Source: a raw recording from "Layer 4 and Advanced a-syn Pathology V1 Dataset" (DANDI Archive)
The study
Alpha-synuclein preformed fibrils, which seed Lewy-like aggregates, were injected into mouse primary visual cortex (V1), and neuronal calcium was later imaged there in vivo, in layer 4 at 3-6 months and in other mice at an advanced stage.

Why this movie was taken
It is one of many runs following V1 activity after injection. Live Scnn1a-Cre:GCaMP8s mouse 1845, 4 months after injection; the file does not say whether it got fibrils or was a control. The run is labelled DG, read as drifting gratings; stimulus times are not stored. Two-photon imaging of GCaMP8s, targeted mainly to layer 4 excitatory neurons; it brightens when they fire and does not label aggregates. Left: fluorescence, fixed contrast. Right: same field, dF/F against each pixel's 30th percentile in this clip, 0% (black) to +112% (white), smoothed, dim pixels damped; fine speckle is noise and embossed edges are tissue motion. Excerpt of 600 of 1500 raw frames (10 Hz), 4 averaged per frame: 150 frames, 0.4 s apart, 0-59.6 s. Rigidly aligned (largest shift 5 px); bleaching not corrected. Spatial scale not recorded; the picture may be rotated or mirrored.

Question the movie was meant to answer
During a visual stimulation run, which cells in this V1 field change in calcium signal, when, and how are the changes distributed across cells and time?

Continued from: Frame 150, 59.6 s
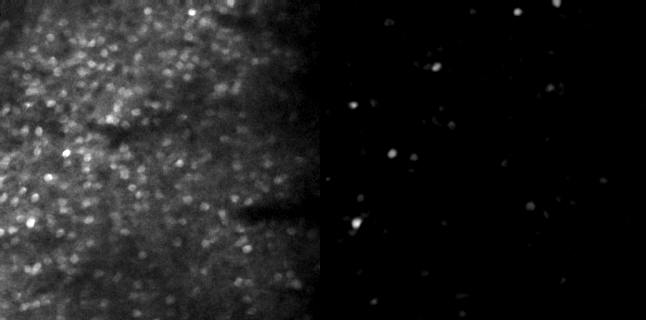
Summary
Layer 4 excitatory neurons receive visual input from the thalamus. Each cell's spiking depends on that drive, recurrent excitation and inhibition, and GCaMP8s reports the resulting calcium rise. In this minute, small sets of neurons took turns firing and the population never switched on as a whole. Of roughly 340 somata, about 20-30 stood well above baseline during the first 5 s and about 8-18 at most later moments. The clearest lulls were at 17.6-18.0 s and 40.0-40.8 s, with about five to seven active cells. Compact new sets appeared at 10-12 s, 18-19 s, 26.8-27.6 s, 41-42.4 s, 45.6 s, 53.6-54.4 s and 58-59 s. Cells with similar onsets often stopped at different times. Some fired for about two seconds, as below the lower vessel shadow at 26.8-28.8 s, while others held for many seconds or returned in bouts.

The repeated swelling and collapse of the diffuse signal is mostly not a network event. Bright tissue, dim tissue, inactive somata and even the blood vessel shadow rise and fall by nearly the same fraction, as a brightness or focus change would make them. A smaller neuropil part may be mixed in. Several apparent lulls and recruitments (9.6, 20.0, 22-23, 35.6, 46.4 s) come largely from these swings. The field also ends about 30% dimmer than it began, with a small drift in the focal picture, so that decline does not establish a fall in network activity.

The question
The movie answers this partly. It clearly shows which cells change and when. Scattered somata across the field change, and the active set differs between 0.0, 20.0, 27.2, 35.6 and 59.6 s. Most neurons are near baseline at any one moment, changes are staggered, and some cells are reused. A bright-side soma below baseline at 0.0 s is active at 27.2 s and the strongest at 59.6 s. The movie cannot show whether gratings caused these changes, because stimulus times are absent and the recruitments show no established cycle. Nor can it show tuning or any alpha-synuclein effect. Dim-side counts and diffuse changes are less reliable than compact somatic rises.

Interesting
1. Adjacent somata sometimes hand activity to each other, as in the upper-field pair (20-27 s) and between neighbours on the bright side (31-44 s). This is not a general rule here: across 44 touching or nearly touching active pairs, the mean correlation is 0.05-0.10, no lower than for distant pairs (about 0.00-0.05). Largely independent firing of intermixed neighbours would give such handovers by chance, so local inhibition need not be invoked. The absence of excess alternation is fairly secure for one minute; timed gratings would show whether the neighbours differ in tuning.

2. One bright-side soma is bright in raw fluorescence throughout, yet after its first seconds changes little in dF/F apart from a brief rise at 35.6-36.4 s. It could have high expression, sustained firing or poor calcium handling, possibly from ill health. I am fairly sure of the pattern, not its meaning. Compare nuclear filling in unclipped data and repeat-session activity, then stain the same cell for phosphorylated alpha-synuclein.

3. Fast field-wide brightness swings of the same kind occur in another run of this mouse and in a spontaneous run of a different mouse, so they need no visual stimulus. Axial tissue motion is a likely source, being a known problem when imaging behaving mice [PMC7318612]. Neuropil in mouse V1 does respond to gratings and fluctuates coherently across the surface [PMC5519560], so a real neuropil part cannot be excluded. A calcium-independent reference fluorophore with pupil and running records would separate them.

